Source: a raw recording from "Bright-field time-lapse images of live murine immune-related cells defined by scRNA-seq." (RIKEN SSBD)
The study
Single live mouse cells were filmed without labels, then isolated by an automated cell picker and profiled by single-cell RNA sequencing, which gave each cell its type. One set covers three cell lines (T cell, leukemia, hematopoietic progenitor); the other covers primary blood CD4+ T, CD8+ T and B cells.

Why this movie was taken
It is one of many recordings pairing a cell's appearance over time with its sequenced type, and was not chosen for any event. It shows one cell assigned to the T cell line; the three lines were apparently imaged as a mixture (inferred from the file name). Greyscale transmitted light, Nikon Ti2-E, 20x objective, one focal plane; brightness is optical contrast that depends on focus, not a reporter. 30 frames, 1 min apart, 0 to 29 min. Field 32 x 32 µm, enlarged 4x (bicubic) from 100 x 100 px, 0.08 µm per pixel as shown, so enlargement adds no real detail. Contrast is fixed; no frames were dropped or averaged. The crop appears re-centred on the cell in each frame (inferred), so travel across the dish cannot be read. No treatment is recorded; medium, temperature and substrate are unknown.

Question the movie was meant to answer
What do this cell's outline, surface and internal texture look like, and do they change over 29 min?

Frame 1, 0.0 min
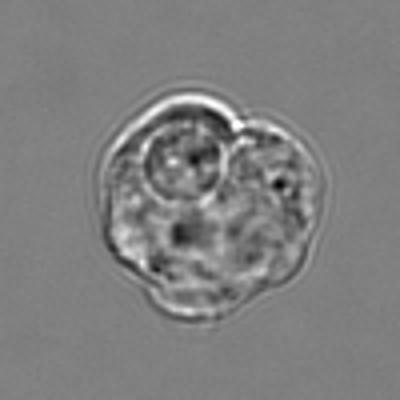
A T cell line grows as loose, roughly round lymphoblasts. Each cell has a large nucleus with nucleoli, a thinner layer of cytoplasm holding mitochondria and vesicles, and an actomyosin cortex under the membrane. In other lymphocytes, cortical tension keeps the cell round, while local weakening or actin growth lets it push out blebs, ruffles or a leading lobe within seconds to minutes. The recording applies no known stimulus; it asks how stable this cell's form and interior are over 29 min, before sequencing gives its identity.

The cell is now about 18 µm across, large for a lymphocyte and consistent with a growing line cell. Its cortex is not evenly rounded: a sharp cleft separates two shoulders, and a smooth lobe bulges from the opposite side, so tension or protrusion differs around the edge. The outline is continuous and the interior richly textured, with no sign of rupture. Beneath one shoulder sits a sharply bounded, round body about 6 µm wide with granular contents. It could be a large vacuole, an engulfed cell fragment, or a body lying against the cell; it seems small for the main nucleus, whose border I cannot trace. The dark patch near the centre may be a nucleolus, but without a label that is a guess.

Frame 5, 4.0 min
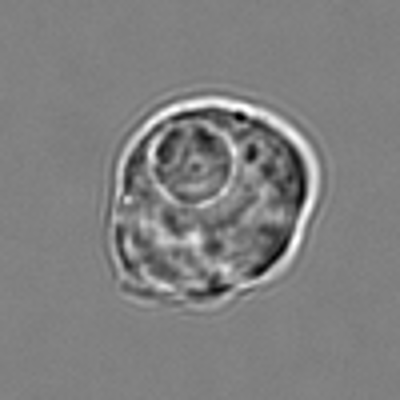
The cell keeps remodelling its cortex, pushing out and withdrawing broad lobes within about a minute. The original cleft and opposite lobe are gone within the first minute. A new lobe then swells from the lower flank, a notched shoulder follows on the side, and by 4 min most of the edge is smooth, with only a thin lip at the base. Smooth, short-lived lobes that move around the edge fit blebbing, in which pressure pushes membrane out where the cortex is weak and actomyosin then pulls it back; in other cells a bleb expands for about 10 to 30 s and retracts over 1 to 2 min (PMC4632591). Actin-driven ruffling could look similar at one frame per minute.

The round body is sharp again at nearly the same size, about 6 µm, after fading and briefly showing a dark rim. It probably persisted while the cell rolled or shifted through focus, rather than dissolving and re-forming. While it was faint, a ring about 2.5 µm wide showed beside it at 1 and 2 min, possibly a smaller neighbouring vesicle. Whether the body lies inside the cell is still unsettled. The central dark patch did not persist, which weakens my nucleolus guess, whereas a dense granule beside the round body recurs throughout and may be a lipid droplet or lysosome.

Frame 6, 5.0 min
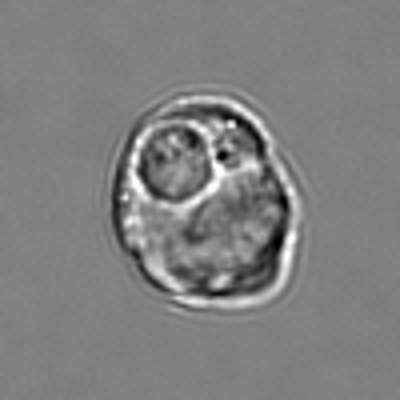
The cell changes from nearly round to pear-shaped within a minute, most likely because its cortex contracts along one flank while pressure pushes cytoplasm elsewhere. The flank beyond the dense granule draws in and flattens, the base fills out into a smooth bulge, and the thin lip there is gone. The cell narrows from about 16 to 15 µm but keeps its length, so this is probably a change of shape or a partial roll rather than loss of volume.

The round body stays near 6 µm across, and the dense granule remains beside it, so the two probably sit in the same cell. A rim of cytoplasm now separates the body from the cell edge on its outer side, which favours a vacuole or engulfed fragment over an attached neighbour, although one focal plane cannot exclude overlap. A band running from the body to the indented flank sets off a small granular pocket from a smoother region below. That region may hold the main nucleus, but this is a guess.

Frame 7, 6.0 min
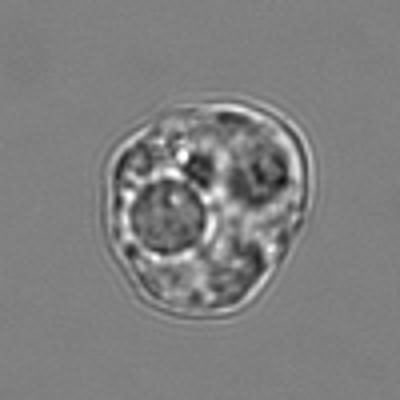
The cell has probably rolled, carrying its contents with it, while its cortex kept adjusting. The round body shifts about 3 to 4 µm relative to the cell, from beneath one shoulder to midway along the flank. The broad bulge moves from the base to the opposite shoulder in the same rotational sense, leaving the base narrower. Rotation of the whole cell by about a sixth of a turn explains both better than separate organelle transport and blebbing, though one frame per minute cannot exclude a new lobe.

The round body stays about 6 µm wide, and granular cytoplasm now borders it on nearly all sides, strengthening the case for a large vacuole or engulfed fragment inside the cell. Beside it is a larger dark cluster, which may include the earlier dense granule. The smooth region I suggested as the nucleus has given way to coarse patches, including a dark mottled area beneath the bulging shoulder. Tilt or a focus change could expose such contents, so the nucleus remains unplaced.

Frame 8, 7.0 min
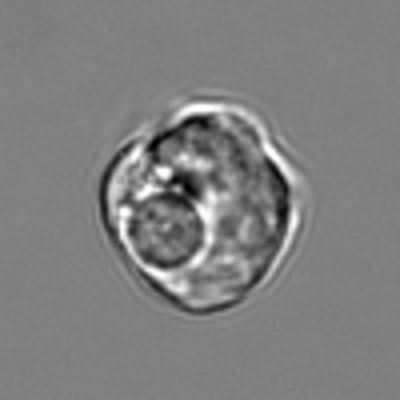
The cell's cortex is breaking up its smooth contour again. The broad shoulder bulge draws in, and within a minute the edge forms a cap-like lobe with a notch on either side, plus a shallow crescent along the flank above the round body. Uneven contraction, with pressure bulging the weaker cortex between, would explain this. The thicker edge contrast suggests some tilt or focus change too, so the lobes may partly be surfaces at other heights coming into view. The cell stays about 16 µm wide, giving no clear sign of swelling or shrinkage.

The round body remains about 6 µm wide and shifts only about 1 µm, together with the dark cluster and bright granule beside it. They probably share one cytoplasmic region. The body now almost meets the lower flank, so the broader surround at 6 min depended on viewing angle or cell shape, and its being internal is likely but unproven. The dark patch under the old shoulder has given way to finer, more even texture, possibly nucleus, though I see no nuclear border.

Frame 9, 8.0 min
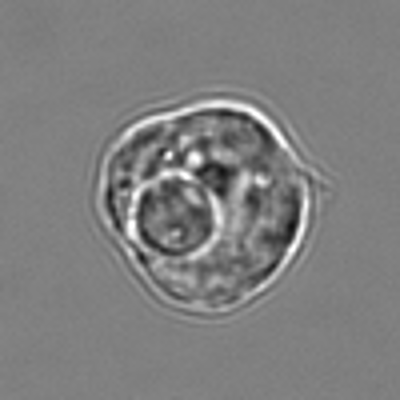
The cell's cortex has evened out again: the cap-like lobe and its two notches are gone within a minute, leaving a broad, smooth contour about 16.5 µm across. Recovered cortical tension could pull the lobes in this way, though the uniformly bright rim shows that focus changed too, so some lobes may simply have left the focal plane.

On the flank away from the round body, the membrane now forms a fine, tapering projection reaching about 2 µm beyond the edge, beside a small indentation. It is too thin and straight for a bleb. It is more likely a filopodium, a retraction fibre or a ruffle seen edge-on; one frame cannot separate these.

The round body keeps its size and shifts a little under 1 µm relative to the cell, while the dark cluster and a bright granule move the same general way by about 1.5 µm, which suggests a small roll. The bright spots inside the body are rearranged, so its contents may be mobile, or a different depth may be in view.

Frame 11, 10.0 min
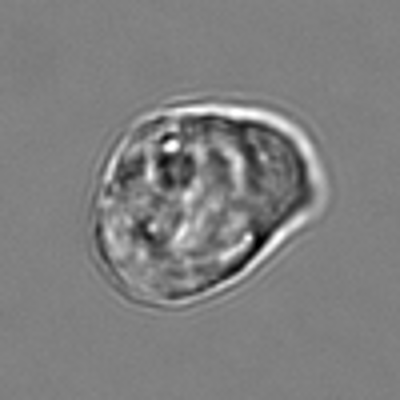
The cell has abandoned its rounded form for a polarised one, pushing a broad lobe from the flank away from the round body's last position. At 9 min it was still roughly round, with several shallow shoulders, and the fine projection was gone. Within the next minute it lengthened to about 19 µm and narrowed only slightly, to about 15 µm, with one flank drawn into a shallow waist. Cortical contraction along that flank could be driving cytoplasm into a weaker region, or actin could be extending a leading lobe. The lobe's fine, even texture suggests few large organelles. Its thick, blurred rim suggests it sits at a different height, so tilt may exaggerate the elongation.

The round body's border, clear at 9 min, is no longer visible, yet a bright granule stays within about 1 µm. The dark material beside it now looks like a small round body about 3 µm wide with a bright wall, perhaps a second vacuole or vesicle. A large in-plane roll is therefore unlikely. The large body probably moved out of focus, as before, though collapse or expulsion cannot be excluded. Whether this polarity brings migration cannot be read in a re-centred crop.

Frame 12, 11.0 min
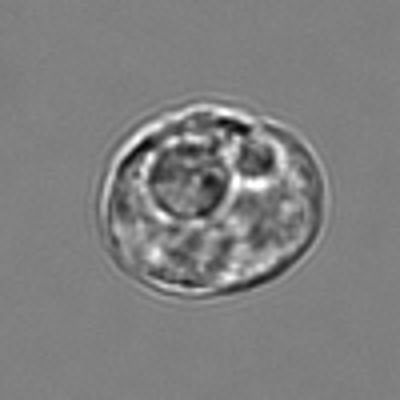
The cell has given up its polarised form within a minute. The lobe and the waist behind it are gone, leaving an oval about 18 by 15.5 µm, with only a slight kink beside a shallow shoulder. The 10 min lobe was therefore transient. Cortical tension probably pulled it back, although an end-on tilt could also shorten the outline.

The round body is sharp again, about 6.3 µm wide, so the disappearance at 10 min was probably defocus, and collapse or expulsion is now unlikely. It lies about an eighth of a turn further round the cell than at 9 min, so the contents probably rolled as the lobe withdrew. Granular cell material surrounds it, which favours an internal vacuole or engulfed fragment, though overlap remains possible. It contains a compact dark spot. A nucleus with a nucleolus could look like this, but the body still seems small for this cell's main nucleus.

Beside it, a second round body about 3 µm wide is now sharp. It is probably the recurrent dark cluster brought into focus: relative to 9 min it has swung round the cell in the same sense and by a similar angle as the large body. Another vacuole, or formation within this minute, cannot be excluded.

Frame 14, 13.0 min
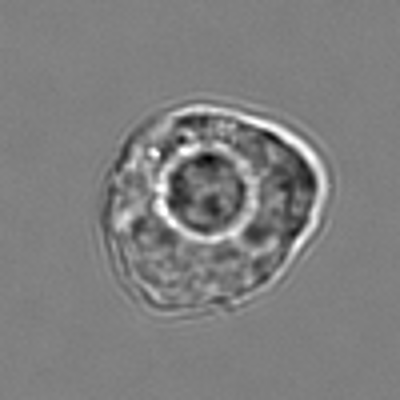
The cell reshapes its cortex in two steps while its organelles keep their own arrangement. By 12 min its long axis has swung about a quarter turn, giving a bluntly angular cell about 18 by 16 µm, yet the large round body and its smaller neighbour move only about 1 µm. The cortex is therefore probably redistributing tension around the cytoplasm rather than the whole cell rolling in plane. By 13 min one side forms a broad shoulder, while the base carries a small notch and a thin, membrane-like lip.

At 12 min the 3 µm body persists, with what may be a third, about 2 µm wide, beside it, so a cluster of vacuoles is plausible. By 13 min neither is distinct, and the large body lies about 2 µm nearer the cell centre, which suggests a tilt or internal displacement. It remains about 6.4 µm wide, with over 3 µm of cell around it. This favours a vacuole or engulfed fragment, but its thicker halo signals defocus, and overlap remains possible. Its internal spots rearranged again.

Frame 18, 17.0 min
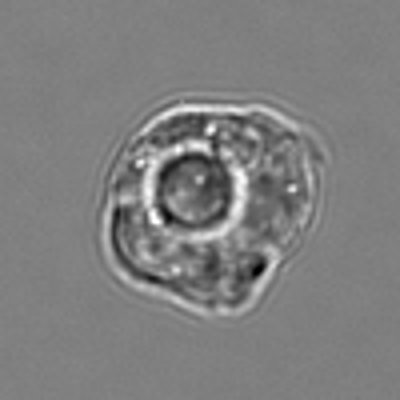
The cell keeps its interior organised while its cortex goes on changing shape. At 14 min one flank carries a thin, uneven veil of membrane. By 15 min this is gone and the cell is smooth but angular, tapering to the base. A slight kink near the base at 16 min then deepens into a notch by 17 min, setting off a blunt basal lobe. Local actomyosin contraction probably pinches the edge there while pressure rounds out the lobe, though ruffling or tilt could contribute. The cell remains about 17 µm across.

The large body moves by only about 1 µm overall, so a substantial in-plane roll is unlikely. Its 3 to 3.5 µm neighbour reappears at 14 min in nearly its former relation to it, so its loss at 13 min was probably defocus. At 16 min their borders meet along a flattened edge, as pressed vacuoles or engulfed bodies might; I see no fusion. A bright granule stays beside this junction, suggesting a linked cluster of organelles. The nucleus is still unplaced.

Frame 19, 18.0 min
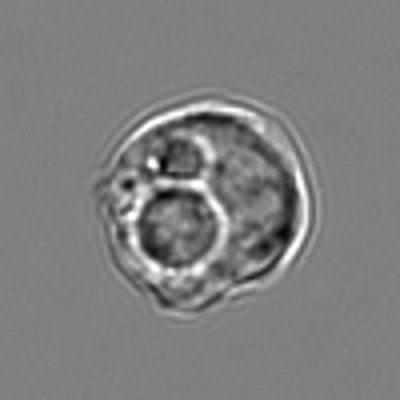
The cell turns its organelle cluster by roughly an eighth of a turn within a minute and carries it from near the centre to beneath one flank, the large body moving about 3 µm relative to the cell. The large body, its smaller neighbour and the bright granule beside them all swing in the same sense and keep much of their mutual arrangement, so they probably sit in one mechanically linked patch of cytoplasm. Whole-cell rolling or internal cytoplasmic rotation could do this. The deep notch does not follow: it is gone, the flank beyond it has rounded out, and a shallower indentation marks a low basal lobe, so the cortex is also remodelling independently.

The neighbour, about 3.5 µm across, is now sharp and pressed flat against the large body, which is about 6.5 µm wide. An intact partition separates them, so they have not visibly fused; the clearer contact may come from tilt. This mutual flattening fits soft, membrane-bound vacuoles or engulfed bodies. The finely mottled region opposite them could hold the nucleus, perhaps displaced by the pair, but I cannot trace a complete nuclear border.

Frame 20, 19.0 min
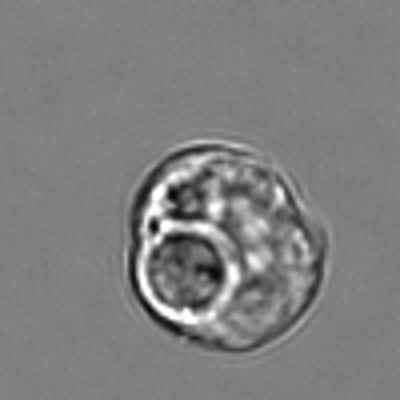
The cell has smoothed its cortex again: the low basal lobe and its indentation are gone within a minute, leaving an outline about 15.5 by 16.5 µm with only a shallow dent on the flank opposite the large body. Renewed cortical tension could do this, but the edge has switched from bright to dark contrast, so a tilt or focus shift contributes and the slight narrowing is not evidence of volume loss.

The large body, about 6.4 µm across, has shifted only about 0.5 µm relative to the cell, but the membrane has drawn in around it, so it now lies just beneath the edge. The cell edge passes smoothly around it without a cleft, which favours an internal vacuole or engulfed body over an attached neighbour. Its smaller companion stays on the same side but has lost its clear outline; the partition persists, so I see no fusion. A dark patch now lies inside the large body, either mobile contents or another depth. The region I suggested as nucleus now looks coarsely granular, which weakens that guess.

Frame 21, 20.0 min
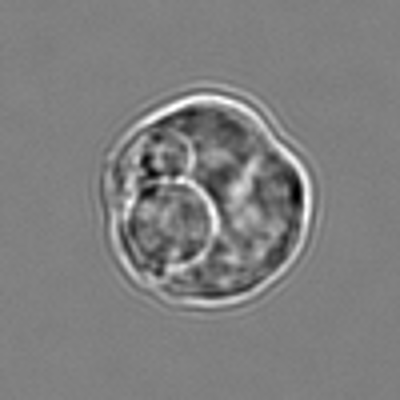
The cell holds its organelle pair in place while its cortex shifts. The large body moves less than 0.5 µm relative to the cell, so there is no appreciable in-plane roll. The dent on the opposite flank, however, now lies about 3 µm further along the edge, beside a rounded shoulder. Contraction probably relaxed at one site and strengthened nearby, although the edge has returned from dark to bright contrast, so a focus change may contribute.

The large body is now about 6.6 µm across, against about 6.1 µm at the start, a slow gain through repeated focus changes. It may therefore be swelling, as a vacuole taking in fluid would.

The companion is sharply outlined again, about 4 µm wide, in the same place against the large body. Its blurring at 19 min was therefore probably defocus, and the intact partition still argues against fusion. The membrane dips slightly where the two meet beneath it and at the large body's other end, which suggests that these bodies bear on the cortex. The large body's dark patch has given way to fine mottling, from either mobile contents or another depth. I still see no nuclear border.

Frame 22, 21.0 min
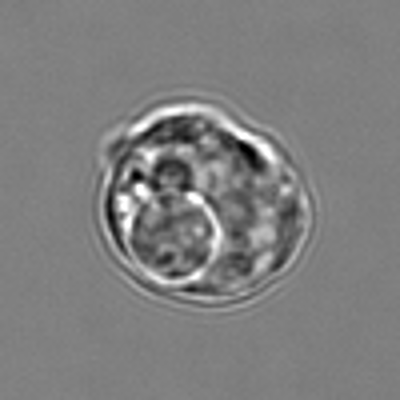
The cell is reshaping its cortex again, becoming flatter (about 16.5 by 15.5 µm), while its organelle pair stays together. Near the companion body, a faint flap of membrane about 1.5 µm long now projects beyond the edge, probably a small bleb or ruffle. The opposite dent has moved roughly 2 to 3 µm along the edge, and the dark patch under that flank lies further round in the same sense. The large body shifts only about 1 µm toward the base, so a small roll may contribute but cannot explain all of this.

The large body keeps its size. Its companion, with a dark instead of bright rim, looks smaller, about 3 µm wide; a tilt to another depth is likelier than shrinkage. The bright partition is now interrupted where they meet. That could be an opening between two vacuoles, but both outlines remain separate and the companion's contrast has inverted, so defocus is more likely and fusion is not shown.

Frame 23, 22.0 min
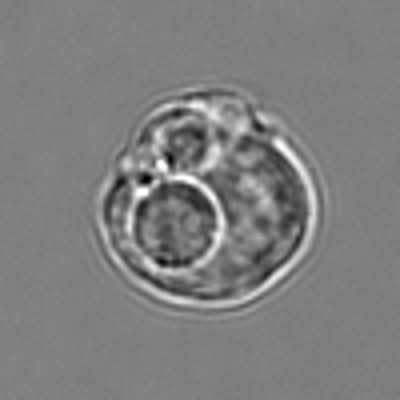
The cell has pushed out a broad lobe on the side where the companion body lies, and its two bodies have drawn apart. This cap, about 10 µm wide, has a notch at each end, consistent with pressure bulging a weakened stretch of cortex between contracted edges. The dent on the neighbouring flank has rounded out, and the small flap is no longer distinct.

The companion moves about 2.5 µm into the lobe, while the large body moves only about 1 µm the same way. Their centres are now about 6 µm apart instead of 5, so cytoplasm flowing into the lobe may have carried the companion, although tilt could add to the apparent separation. The large body's border now closes completely between them, so the gap at 21 min was not lasting fusion.

The body's flattened side has rounded up, suggesting a soft boundary released from contact. It now measures about 6.8 µm, so the slow enlargement since the start continues. Granules remain beside the junction, so the cluster seems loosely linked, not rigid.

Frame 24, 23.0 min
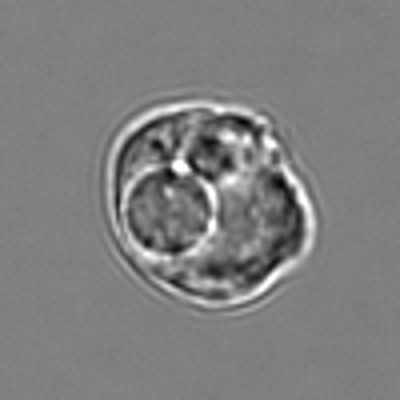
The cell has pulled in its broad lobe within a minute while its organelle cluster swung round. Cortical contraction probably retracted the lobe: one end notch has smoothed away, and at the other only small, bead-like irregularities remain, possibly tiny ruffles or blebs. A new dent with a rounded shoulder forms on the flank opposite the large body.

The companion has moved about 2 µm, while the large body shifts only about 1 µm. Both turn in the same sense around the cell centre, by very roughly a twelfth of a turn, and the bright granule follows along the large body's border. A modest roll or cytoplasmic rotation explains this better than the companion simply returning as the lobe drained, although the changed edge shows that the cortex also remodelled.

The large body keeps its size and stays distinct from the companion, so I see no fusion. The companion's outline is now dark and mottled, probably through a depth change. The region opposite them looks finer and more even again, but still has no traceable nuclear border.

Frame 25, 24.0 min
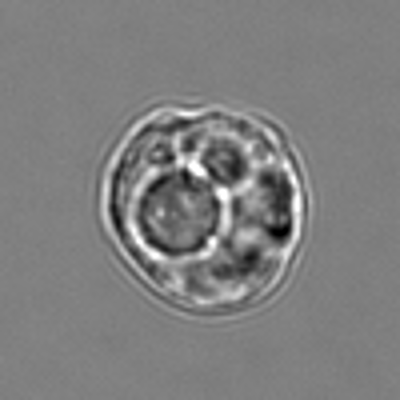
The cell has rounded up again, probably by regaining even cortical tension, while its organelle cluster moves across it as a unit, bringing the large body nearer the centre. The dent and shoulder opposite the large body have filled out and the bead-like irregularities are gone. Only a shallow new dip interrupts the edge near the companion, and width stays about 16 to 16.5 µm, so there is no clear volume change.

The large body, companion and bright granule all shift roughly 1 µm the same way relative to the cell, with little turning. Cytoplasm now separates the large body more widely from its nearest membrane, again favouring an internal position. Cytoplasmic flow as the dent refilled, or a tilt, could carry them; a simple in-plane roll fits less well.

The companion is rounder and clearer, about 3.5 µm across, and a bright boundary still separates the two, so I see no fusion. The even region opposite has become coarsely patchy, with a dark area under the membrane; different depths may be in view, so the nucleus remains unplaced.

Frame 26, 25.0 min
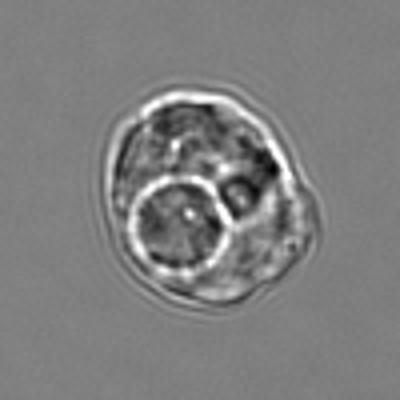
The cell has broken its rounded form again, with two different protrusions appearing within a minute. The dip near the companion has bulged into a broad, smooth cap with a kink at one end. On the adjoining flank, a thin, granular lobe extends about 2 µm beyond a brighter inner contour, with a notch at its base. The cap fits cortex yielding to internal pressure; the thinner lobe could be a bleb, a ruffle or an overhanging surface at another height.

Both bodies lie deeper as finely textured cytoplasm fills the cap. The companion shifts about 3.5 µm relative to the cell and the large body about 2 µm, so the companion swings around its neighbour by roughly 25 degrees. This unequal motion argues against a simple in-plane roll; cytoplasmic flow or tilt is likelier. A flattened, unbroken partition joins them, again without visible fusion. The large body's bright speck lies elsewhere inside it, from mobile contents or a new depth.

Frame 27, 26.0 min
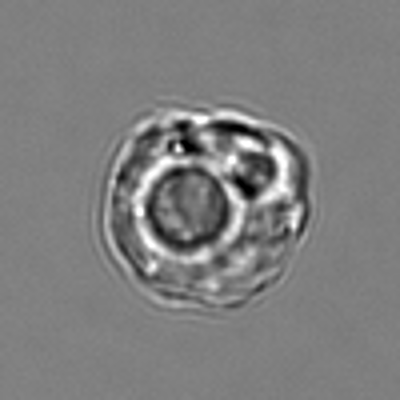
The cell has withdrawn its cap and most of the thin side lobe within a minute, probably by cortical contraction. Its long dimension falls from about 17 to 15.5 µm, with a dark granular cluster now packed beneath the shortened edge. The cortex remains uneven: a rounded shoulder covers the companion, a small notch lies where the side lobe was, and a shallow dip appears at the base.

Both bodies move back toward the former cap, roughly reversing their last displacement: about 2 µm for the large body and 3 µm for the companion, relative to the cell. This link between cap and contents fits cytoplasm flowing back as the cap drained, though a tilt that reversed could do the same. Their centres separate slightly, from about 5 to 6 µm.

The large body remains round, with at least 2 µm of cell around it, again favouring an internal position. Its thickened halo and inner dark ring signal defocus, so the lost bright speck is uninformative. The companion looks more angular but remains separate, with no visible fusion.

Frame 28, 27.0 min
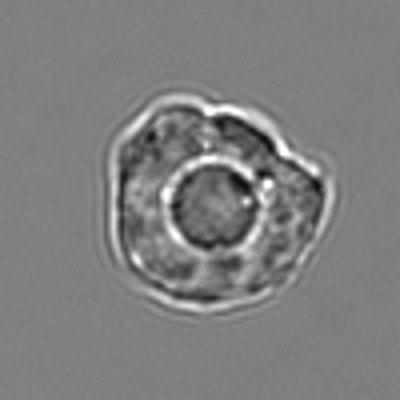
The cell has roughened one side of its cortex into three lobes while the opposite side stays smoothly rounded. A broad lobe, a flatter middle bulge and a blunt, angular shoulder now meet at two notches, consistent with uneven contraction and pressure bulging the weaker stretches. The outline widens from about 16 to 17 µm, but the edge contrast also changed, so swelling is not shown.

The large body shifts roughly 1.5 µm relative to the cell and lies almost centrally, with at least 3 µm of granular cytoplasm on every side. This is strong, though not conclusive, support for an internal vacuole or engulfed body. Its border is sharper and its contents finer, apart from one bright speck near the former companion.

The companion's outline has disappeared, leaving granules near its place. Defocus is likeliest, since earlier losses reversed. Complete fusion would enlarge the large body by about 0.2 to 0.3 µm at once. It measures about 7 µm, less than 0.1 µm more than a minute ago, in line with its slow enlargement and showing no such step, so fusion is unlikely.

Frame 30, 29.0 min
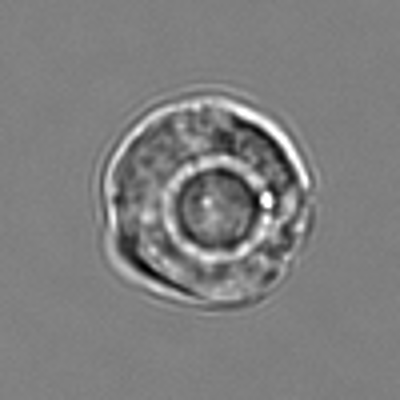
The cell has rounded up again by the end, probably as its cortex regained more even tension, although a new smooth crescent bulges at the base. At 28 min it was an oval about 18.5 by 16 µm, its three lobes replaced by one beside the bright granule. Under that lobe lay a rounded outline about 4 µm wide, touching the large body at the granule. It is probably the companion back in focus, although cortex left beneath a bleb could look similar. By 29 min the lobe has gone and the companion is again unresolved, but the large body shows no step in size, so fusion is not supported.

The large body stays near the centre and the granule on its border turns only about 10 degrees, yet a bright speck inside appears in three well-separated places. If it is one particle, the contents are mobile, favouring a fluid-filled vacuole over a nucleus or solid fragment; different specks at different depths could look similar.

Over 29 min, the cell reshapes its edge minute by minute while the large body slowly enlarges, from about 6.1 to 6.9 µm, or some 40% in volume if it is a sphere. The cell's projected area shows no matching rise. Steady enlargement fits a vacuole gaining fluid, although a swelling engulfed body is possible. The nucleus remains unresolved.

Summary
This T-line cell works as a pressurised body of cytoplasm inside a contractile actomyosin cortex. Where the cortex weakens, pressure probably pushes the membrane outward, and renewed contraction pulls it back; actin-driven ruffling may contribute. The cell starts cleft and lobed (0 min), changes its edge within about a minute at a time, extends a fine projection (8 min), and briefly elongates to about 19 by 15 µm (10 min) before becoming oval (11 min). A basal lobe forms by 17 min and is gone by 19 min; caps appear at 22 and 25 min and retract within a minute each. The cell is nearly round at 29 min, with a basal crescent.

Its interior is more durable. A round body recurs throughout and slowly enlarges, from about 6.1 to 6.9 µm wide, or some 40% in volume if spherical. A 3–4 µm companion is resolved intermittently from 11 to 26 min, probably again at 28 min, with likely earlier glimpses. Both shift with rolling, tilt or cytoplasmic flow. There is no visible division or rupture, and no clear change in whole-cell size.

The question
The movie answers partly. The outline is roughly round, mostly 15.5–18 µm across, and its surface changes almost every minute: cleft and lobe (0 min), smooth edge with a fine projection (8 min), low basal lobe (18 min), dent and bead-like edge (23 min), near-round with a crescent (29 min). These changes are clear, though bleb, ruffle and tilt often cannot be separated. The interior is granular around one persistent large body; its position changes minute by minute, and its width grows by about 0.03 µm per minute. Finer texture varies too, but focus changes prevent a firm reading. The nucleus is never identified. Three other T-line cells of this dataset also keep reshaping their edges but show no comparable body, so it is not a constant feature of the line; a few cells cannot show what is typical.

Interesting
1. The large body enlarges steadily while focus moves back and forth (0–29 min), so real swelling is likelier than a focus effect; moderate confidence. It and its companion press flat against each other (18 min), then separate and round up (22–23 min), with no size step to suggest fusion. They may be soft vacuoles gaining fluid or engulfed, swelling cell material; nuclear lobes or overlap are not excluded. In macrophages, macropinosomes normally shrink by losing salt and water (PMC9203271); swelling vacuoles that fuse mark methuosis, a form of cell death (PMC8261248), which this movie does not show. Z-stacks with DNA and membrane dyes, an acidic-compartment dye, fluid-phase dextran and a viability dye would test this. Engulfed material could also add foreign RNA to the sequencing.

2. As the cap forms and retracts (25–26 min), both bodies move inward and back, the companion further. Cytoplasmic flow may couple protrusion to organelle position; moderate-to-low confidence, because reversible tilt fits too. Fast 3D imaging with an actin reporter, with and without myosin inhibition, would separate them and show whether blebbing drives it.

3. Bright contents inside the large body keep rearranging, notably at 27–29 min, suggesting a fluid interior. Confidence is low, since different depths could look similar. Rapid particle tracking in 3D would distinguish diffusion from refocusing.

